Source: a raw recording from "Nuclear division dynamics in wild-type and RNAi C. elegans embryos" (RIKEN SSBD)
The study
A collection of 3D time-lapse recordings of early C. elegans embryos, either wild type or with one gene silenced by RNAi, made to measure nuclear division dynamics.

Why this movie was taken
It is one of several wild-type (N2) recordings in the collection; no gene is silenced and no treatment is given. It was not selected for what it shows and may be uneventful. Imaging is label-free DIC: there is no fluorescent marker, and grey levels show optical relief, not the amount of any molecule. The six panels are six focal planes of the same embryo, 3.5 µm apart, in reading order (top row left to right, then bottom row), so a nucleus can pass from one panel to the next; six panels do not mean six embryos. Scale 0.158 µm per pixel. There are 180 frames, 40 s apart, from 0 to 119.3 min; time zero is the start of recording, and time since fertilisation is not recorded. Anterior is not marked. Each frame was shrunk and divided by its median brightness, so overall brightness cannot be compared between frames. 23 frames are missing from this copy and appear black; these are gaps, not events. Events shorter than 40 s or between planes may be missed.

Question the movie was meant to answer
When and where do nuclei divide in an untreated early embryo, and how do their positions and the timing of their divisions change over the recording?

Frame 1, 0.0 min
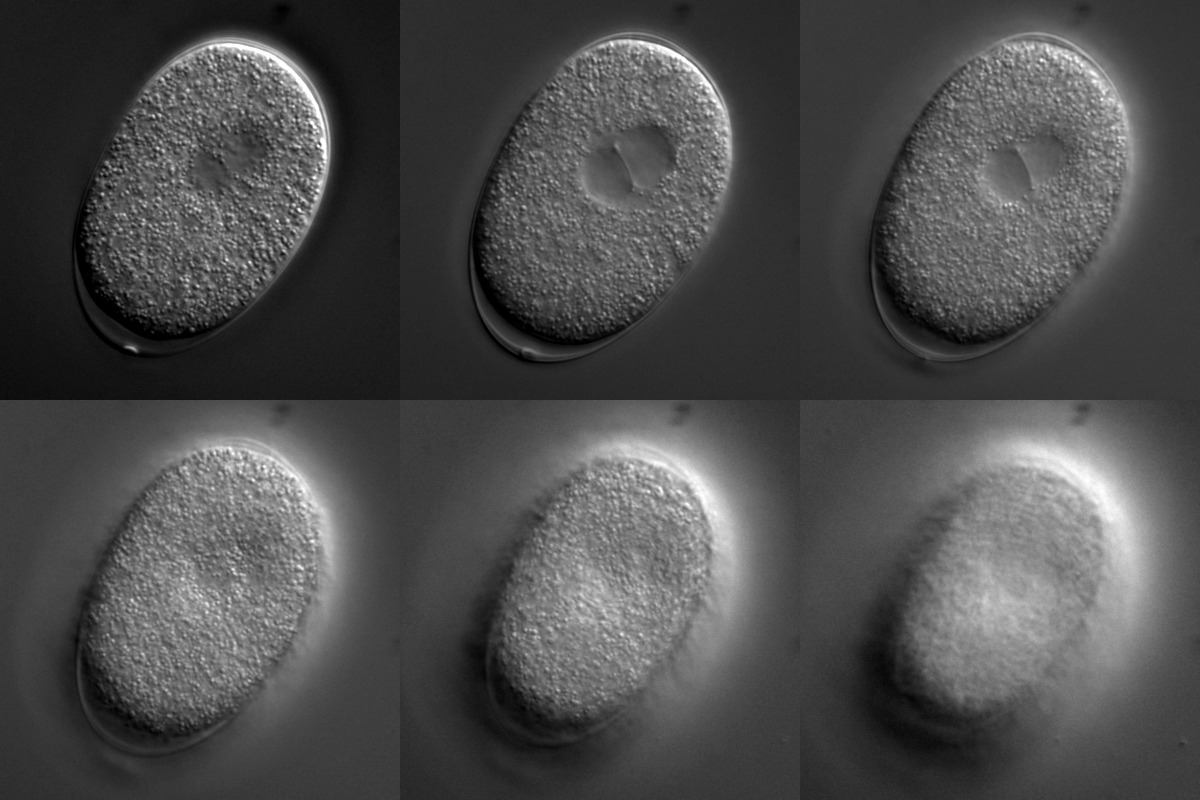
The system is a newly fertilised C. elegans embryo, a single cell (P0) inside its eggshell. Its cytoplasm is packed with yolk and other granules that scatter light in DIC, and nuclei stand out because they exclude them. Normally the sperm brings in the centrosomes and its position sets the posterior pole. The maternal pronucleus is carried along microtubules by dynein to meet the paternal one, usually in the posterior half. The joined pair then moves to the centre and rotates, the spindle forms, and PAR polarity pulls it posteriorly so that division gives a larger AB and a smaller P1. With no gene silenced, this recording should give the untreated timing and positions of this and later divisions.

Now the pronuclei have already met: two smooth, round nuclei press together in the middle planes, still separated by a sharp boundary where their envelopes abut. No spindle or furrow is visible, so P0 is probably in late prophase. The pair lies off-centre, toward the end opposite the wider eggshell gap, so that end is probably posterior; a small body in the gap may be a polar body, which would fit an anterior pole there. The pair sits obliquely, its boundary more than 50 degrees off the long axis, so the unseen centrosomes, if they lie at the two ends of that boundary, would still have to rotate.

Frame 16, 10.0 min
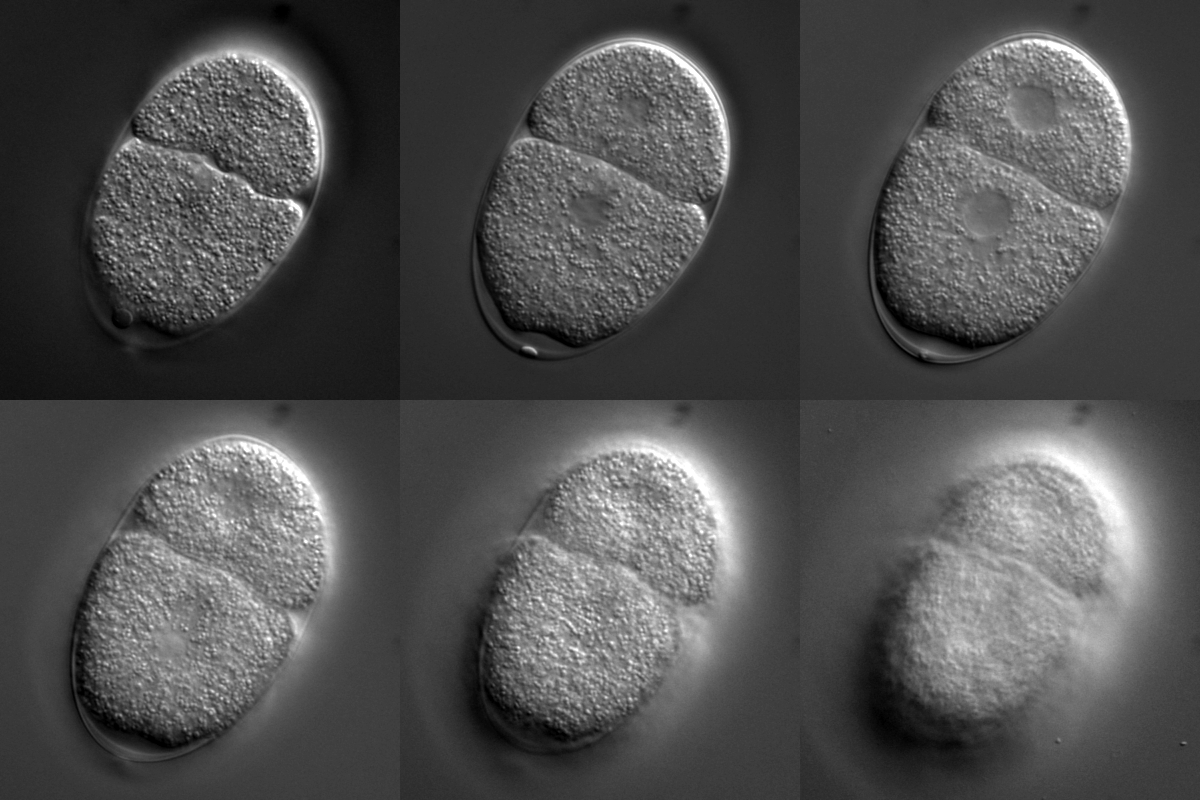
P0 has completed its first mitosis and split unequally into AB and P1. The pronuclear pair first moved toward the cell centre and turned until its junction lay closer to the long axis, as expected if flanking centrosomes were rotating into line. By 3.3 min the two round outlines had gone, consistent with nuclear envelope breakdown and spindle assembly. A furrow was cutting in from both sides by 5.3 min, and the cells were separated by 8.0 min. An actomyosin ring presumably drives this, placed off-centre by a spindle that PAR-regulated cortical dynein pulls posteriorly.

The larger cell lies toward the wide eggshell gap, supporting the earlier anterior call: it is AB, and the smaller is P1. Small nuclei reformed beside the new boundary by 8.0 min, then swelled and moved away from it, probably as they imported protein and followed their centrosomes. Both are now round and intact, so neither cell has entered mitosis.

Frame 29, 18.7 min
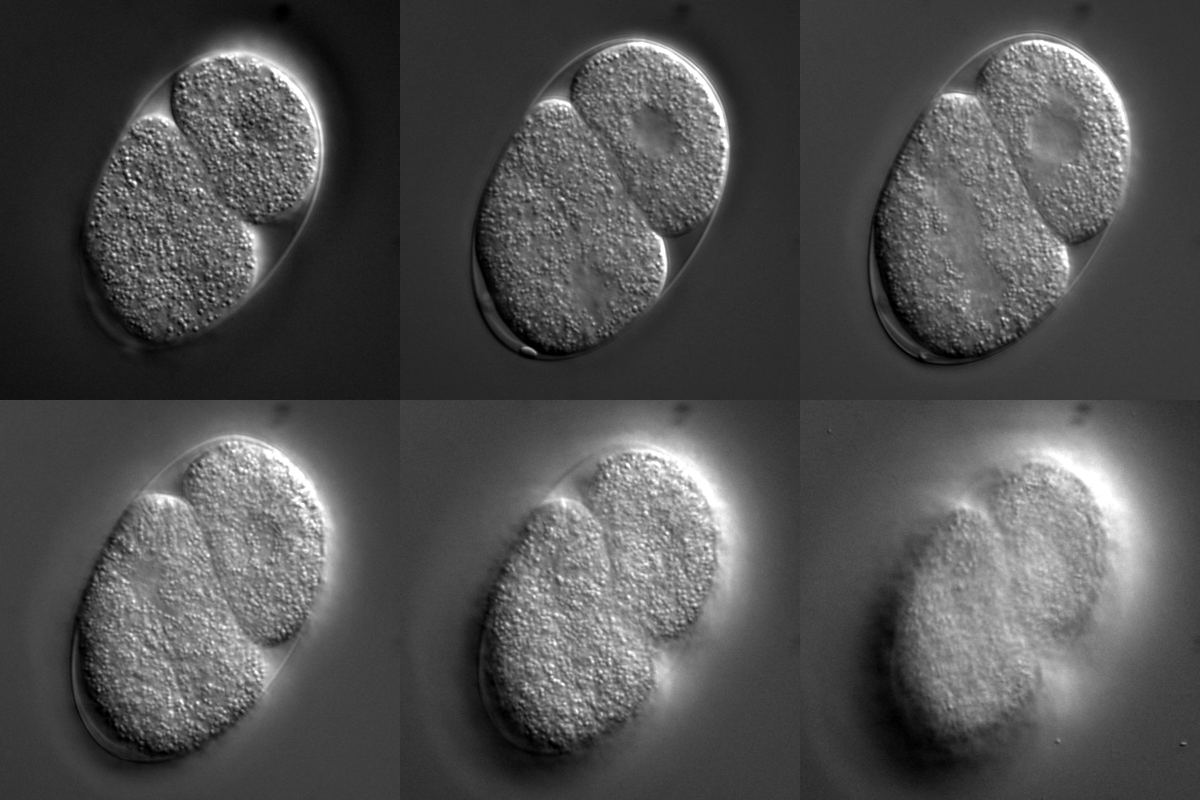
AB has entered mitosis ahead of P1 and now appears to be in anaphase. Its nucleus moved to the cell centre and stayed round through 16.0 min while AB rounded up and bulged into P1, as cells do when cortical tension rises before division. The nuclear outline was collapsing by 17.3 min, so envelope breakdown probably fell in that gap. AB has since elongated quickly, and smooth patches at its two ends, at slightly different depths, fit spindle poles that exclude granules. No furrow is evident yet.

AB's spindle normally forms across the long axis and then skews as the rigid eggshell blocks its lengthening. Here one end of AB has slid toward the posterior alongside P1, deforming it; the daughter from that end should become ABp.

P1's nucleus is still intact. In other work, this lag reflects PAR-dependent enrichment of PLK-1 and CDC-25 in AB, plus stronger checkpoint activity in P1.

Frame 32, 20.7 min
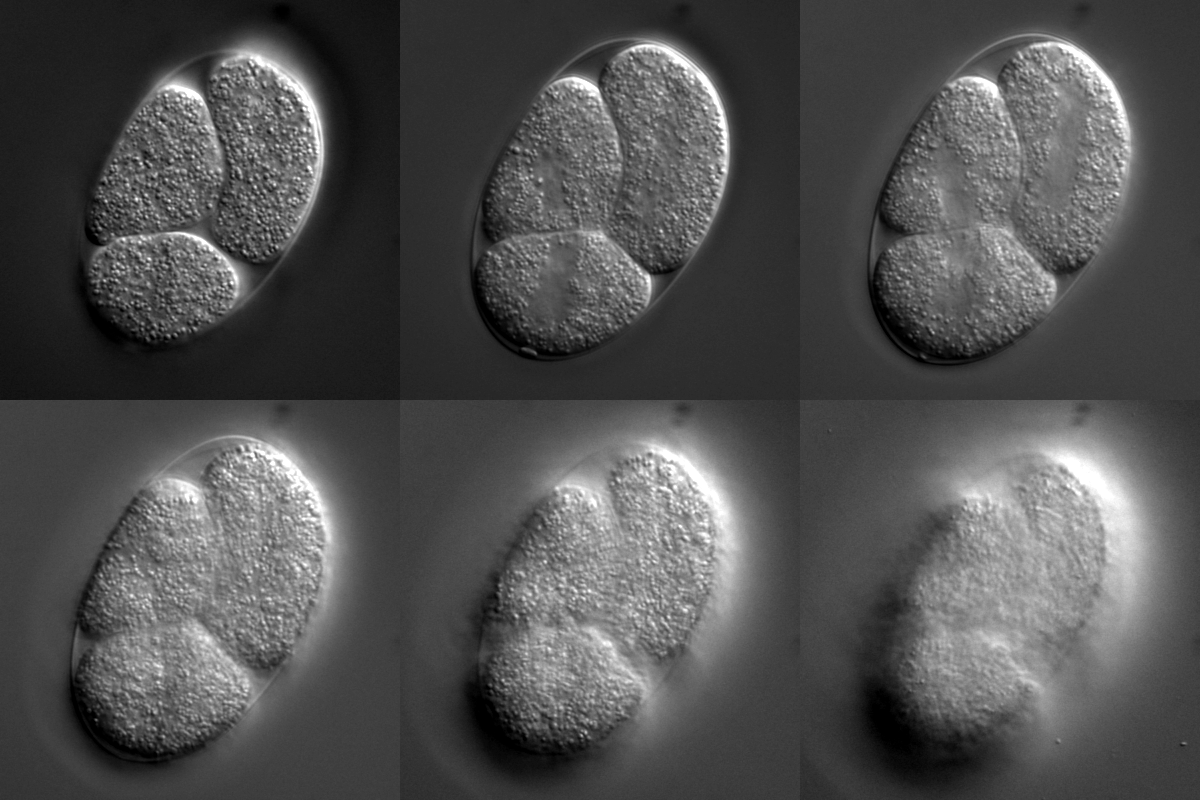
AB has completed its division into ABa and ABp, while P1 has followed it into mitosis. Furrows on both sides of AB's middle were visible by 19.3 min, left a narrow neck at 20.0 min, and have now given way to an almost continuous boundary. This speed fits actomyosin ring constriction set off by anaphase. Granule-poor zones flank the new boundary, but neither daughter shows a clear round nucleus, so their nuclei are probably still reforming.

ABa fills the anterior pole and ABp lies beside P1, as predicted; ABp's side should become dorsal.

P1's nuclear outline was dissolving at 19.3 min, roughly 2 min after AB's. Since then P1 and a granule-free band inside it have lengthened along the embryo's long axis, consistent with a spindle in late metaphase or early anaphase. This orientation would put EMS ventrally and P2 posteriorly, with cortical dynein probably positioning the spindle. P1 has no furrow yet.

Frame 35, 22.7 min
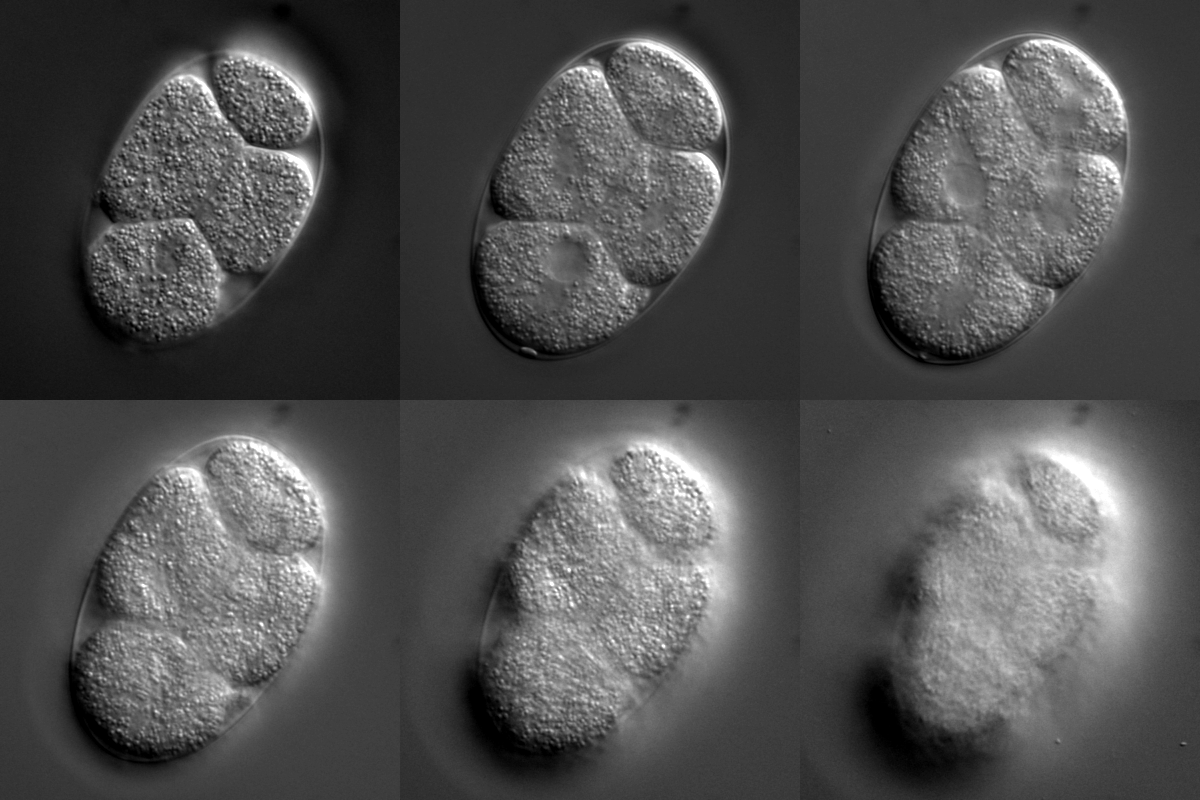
P1 is dividing unequally into EMS and P2, bringing the embryo to the four-cell arrangement. P1 was still elongated without an obvious furrow at 21.3 min. By 22.0 min a deep notch had cut in from its outer side, and the daughters now have distinct rounded outlines, although granule-poor cytoplasm still flanks the division site in the middle planes, so final separation is not established. P1 furrowed about 2.7 min after AB, close to its lag in envelope breakdown. The smaller P2 sits at the posterior pole and EMS on the ventral side, consistent with a posteriorly displaced spindle.

ABp now wedges between its neighbours and touches P2. In other work, P2 signals to ABp through Notch and to EMS through Wnt; DIC cannot show this signalling.

ABa and ABp have meanwhile rebuilt their nuclei. ABa's has swollen into a clear round body near the shared boundary, probably through nuclear import, while ABp's lies slightly deeper, fitting AB's tilted spindle.

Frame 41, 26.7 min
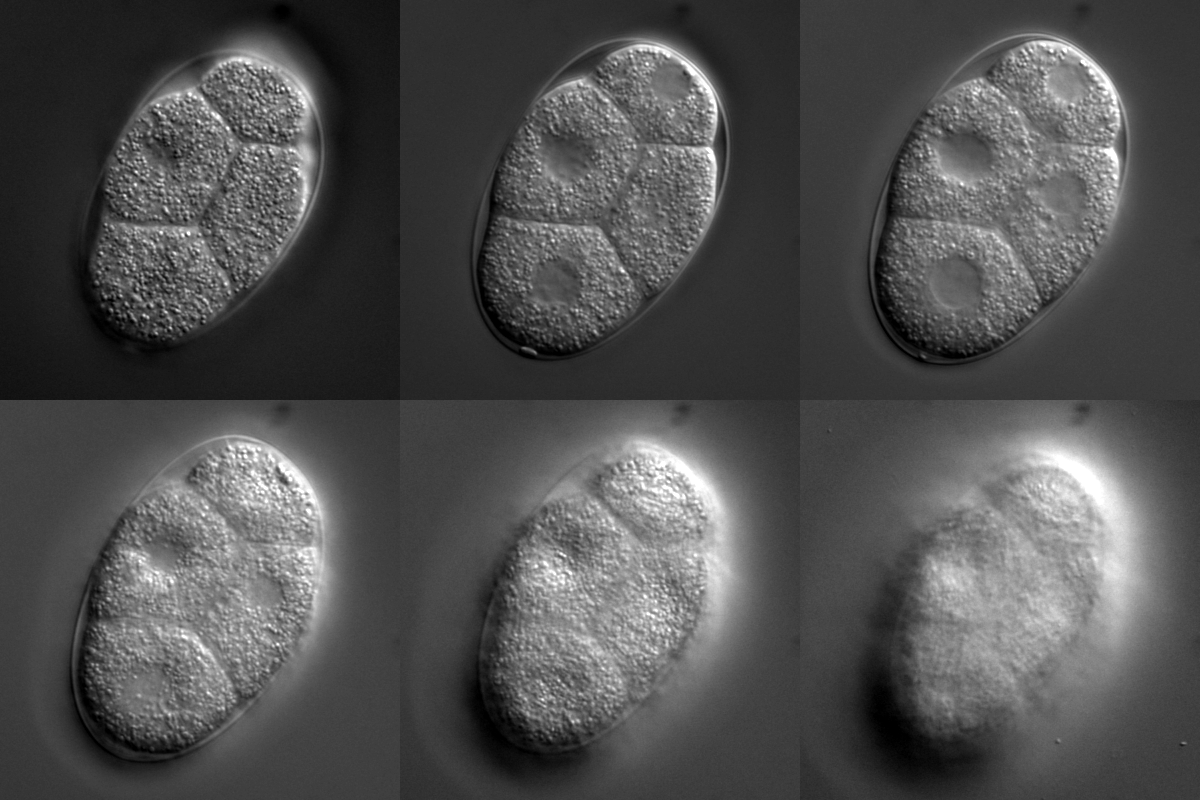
The embryo has settled into four-cell interphase, with all four cells carrying intact nuclei. EMS and P2 rebuilt theirs: the granule-poor patches beside their division site had become recognisable round nuclei by about 24.7-25.3 min. These nuclei then enlarged and separated, with a clear EMS-P2 boundary now between them, so P1's cytokinesis looks complete. The nuclei of ABa and ABp have also grown, probably by continued nuclear import. ABa's has moved from beside the ABp boundary toward its cell centre, and the two now share the same middle planes, lessening their earlier depth difference. Microtubules and dynein probably centre them.

The cells have meanwhile packed together. The gap between ABa and EMS closed by about 25.3 min, and rounded surfaces became straight contacts, consistent with cortical relaxation after mitosis and cadherin-based adhesion inside a confining shell. The rhombus is clear: ABp and EMS touch each other and both end cells, while ABa and P2 stay apart. That geometry fits P2 signalling selectively to ABp and EMS. No cell shows mitotic entry yet.

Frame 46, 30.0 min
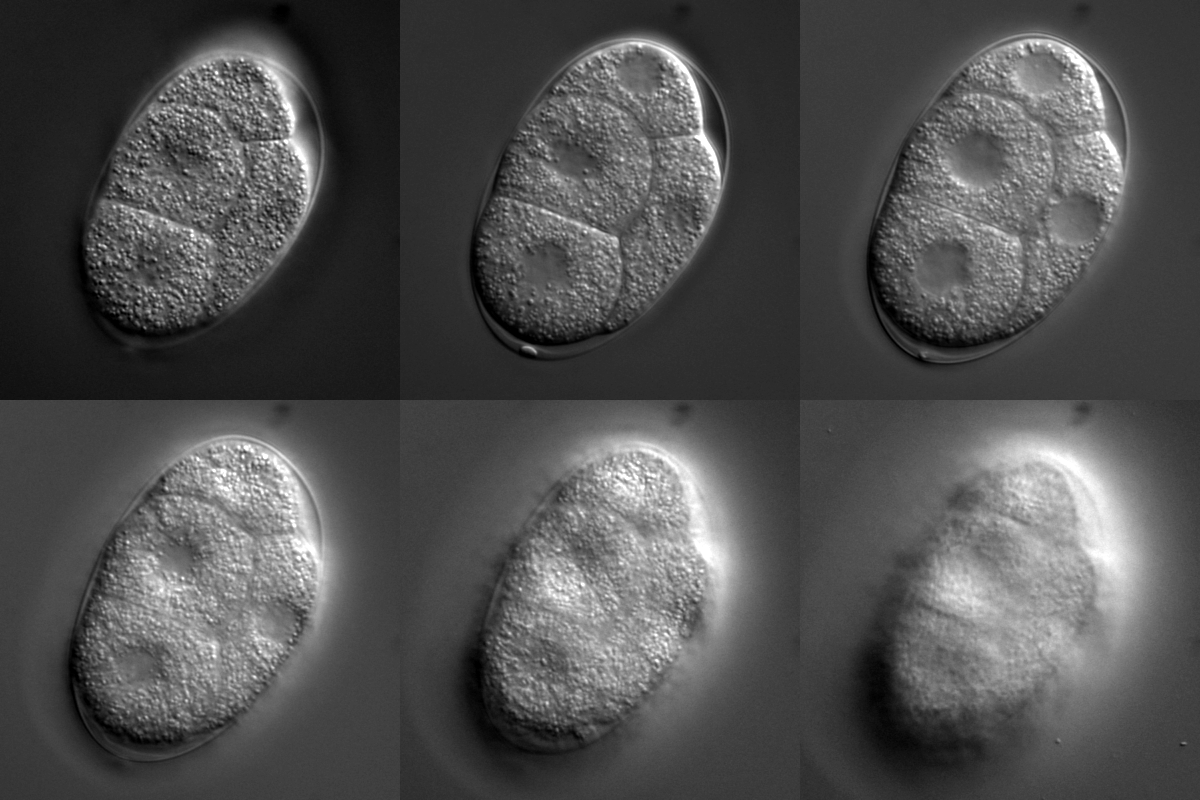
The four cells have kept their nuclei through most of this interval while shifting and tightening their contacts, and ABa and ABp are now probably on the point of mitosis. ABp has rounded up: its straight face against EMS became a convex arc by about 28.0-28.7 min, and EMS is now squeezed into a crescent along the ventral side. This matches the rounding of AB before its division and probably reflects rising cortical tension in ABp. A change in adhesion, or a slight roll of the embryo in its shell, could contribute.

P2 has slid dorsally over the posterior pole, closing the dorsal gap and opening one ventrally, where a notch now separates P2 from EMS. P2's nucleus moved with it, while EMS's shifted toward the ventral surface and anterior. P2 keeps a broad contact with ABp, the geometry Notch signalling needs.

The nuclei of ABa and ABp enlarged until about 29.3 min. At 30.0 min their edges have turned ragged and the granule-free area has shrunk, most in the plane nearer the left surface, so their envelopes are probably just starting to break down. Those of EMS and P2 stay crisp.

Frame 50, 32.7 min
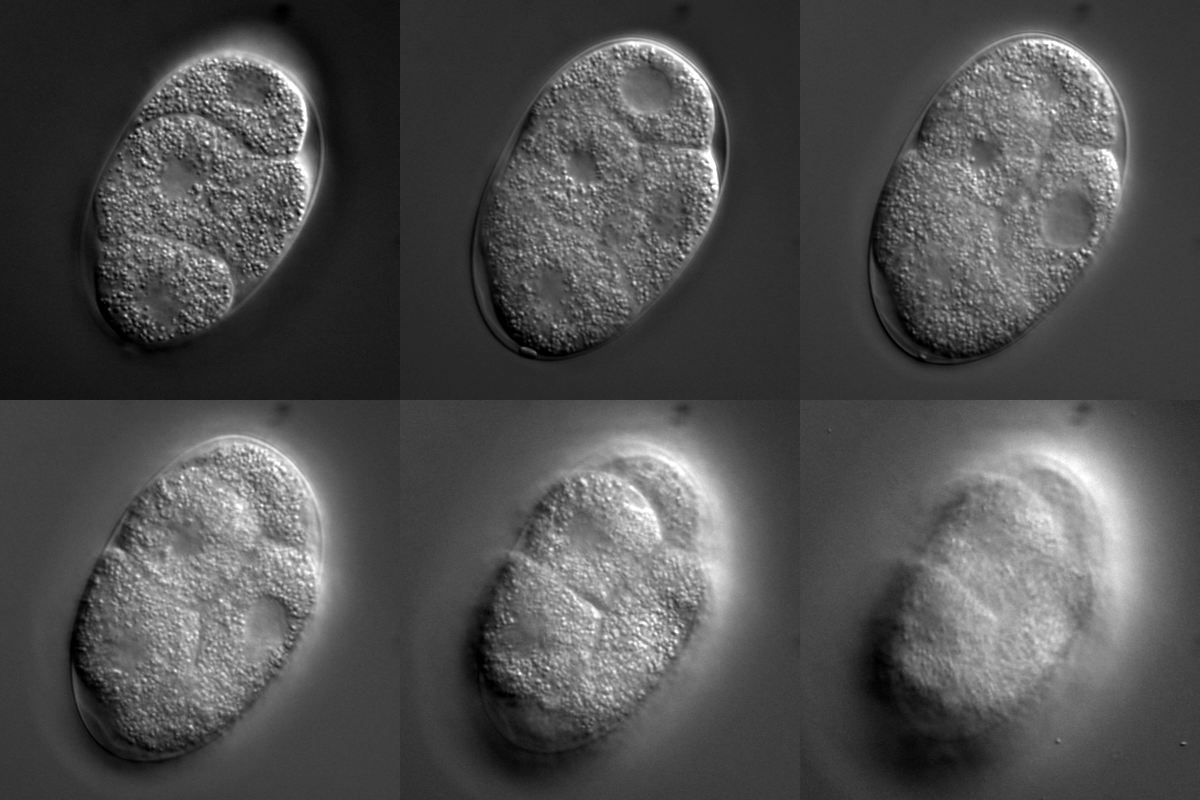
ABa and ABp have entered mitosis almost together and now appear to be in anaphase or early telophase, while EMS and P2 still keep intact, enlarged nuclei. The two AB nuclei had already shrunk to smaller smooth patches by 30.7 min and dwindled further to 32.0 min, which places envelope breakdown close to 30 min, roughly 14 min after AB's. Smooth, granule-poor areas now lie in outer focal planes on opposite sides of each cell, so both spindles probably run through the depth, along the future left-right axis. Cytokinesis is not established.

Between 32.0 and 32.7 min the two cells skewed sharply: in the deeper panels their shared boundary lies much further posterior than in the first panel, and ABp's end there pushes P2 toward the first plane. In other work, chiral actomyosin flows reorient these cells as they divide, by about 20 degrees [PMC7394549], placing left daughters anteriorly. By that rule the first-panel ends should become ABal and ABpl, and the opposite ends ABar and ABpr, establishing left-right asymmetry.

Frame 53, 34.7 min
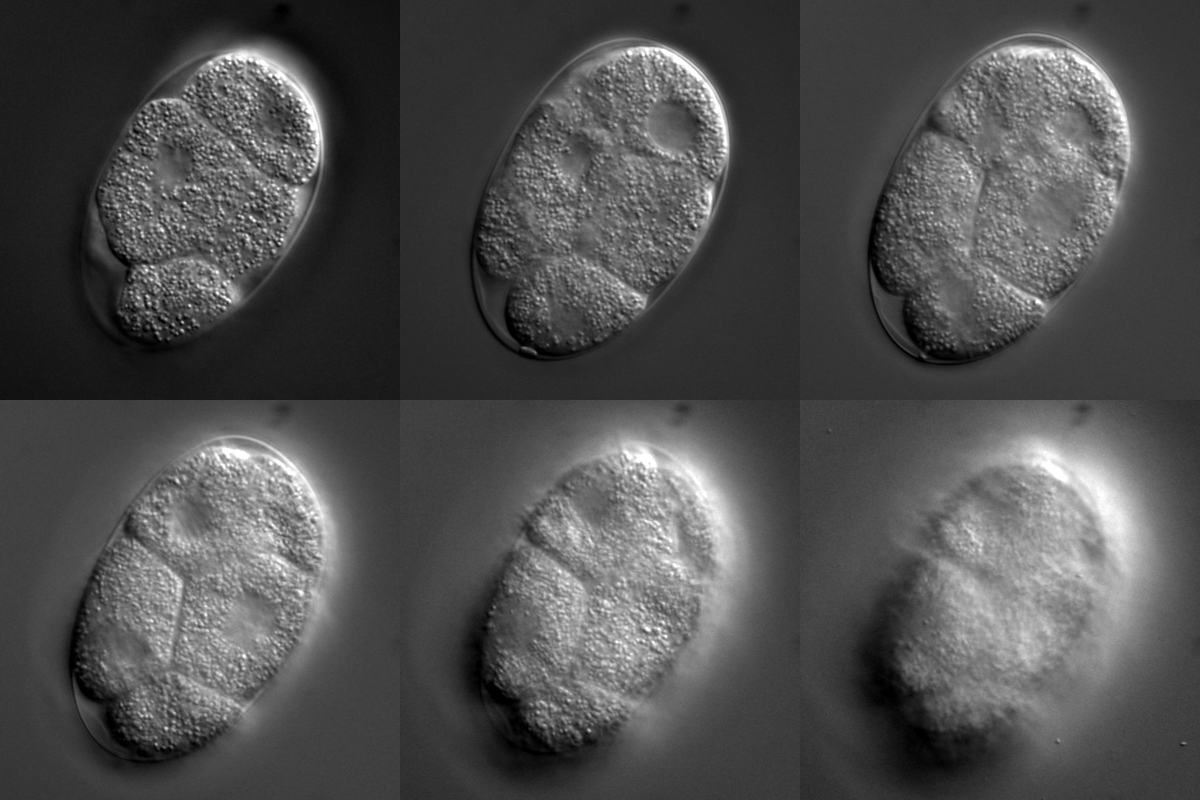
ABa and ABp have separated into four daughters, bringing the embryo to six cells with its left-right skew built into cell positions. By 34.0 min deep clefts and straight boundaries divided them, so cytokinesis is effectively complete, about 4 min after envelope breakdown. Granule-free nuclei are reforming in each: ABal's and ABpl's lie in earlier planes than, and anterior to, those of ABar and ABpr respectively, supporting the chiral assignment.

ABpr now fills the dorsal part of the posterior pole, and P2 has moved ventrally, closing most of its gap with EMS. ABpr probably pushed it there as the shell confined the new daughters. P2 keeps contact with EMS, the geometry for Wnt signalling that in other work orients EMS's next spindle.

EMS is probably entering mitosis: its nucleus was sharply outlined at 34.0 min but is now diffuse, suggesting envelope breakdown is near or under way. P2's remains round and crisp, so EMS appears to lead.

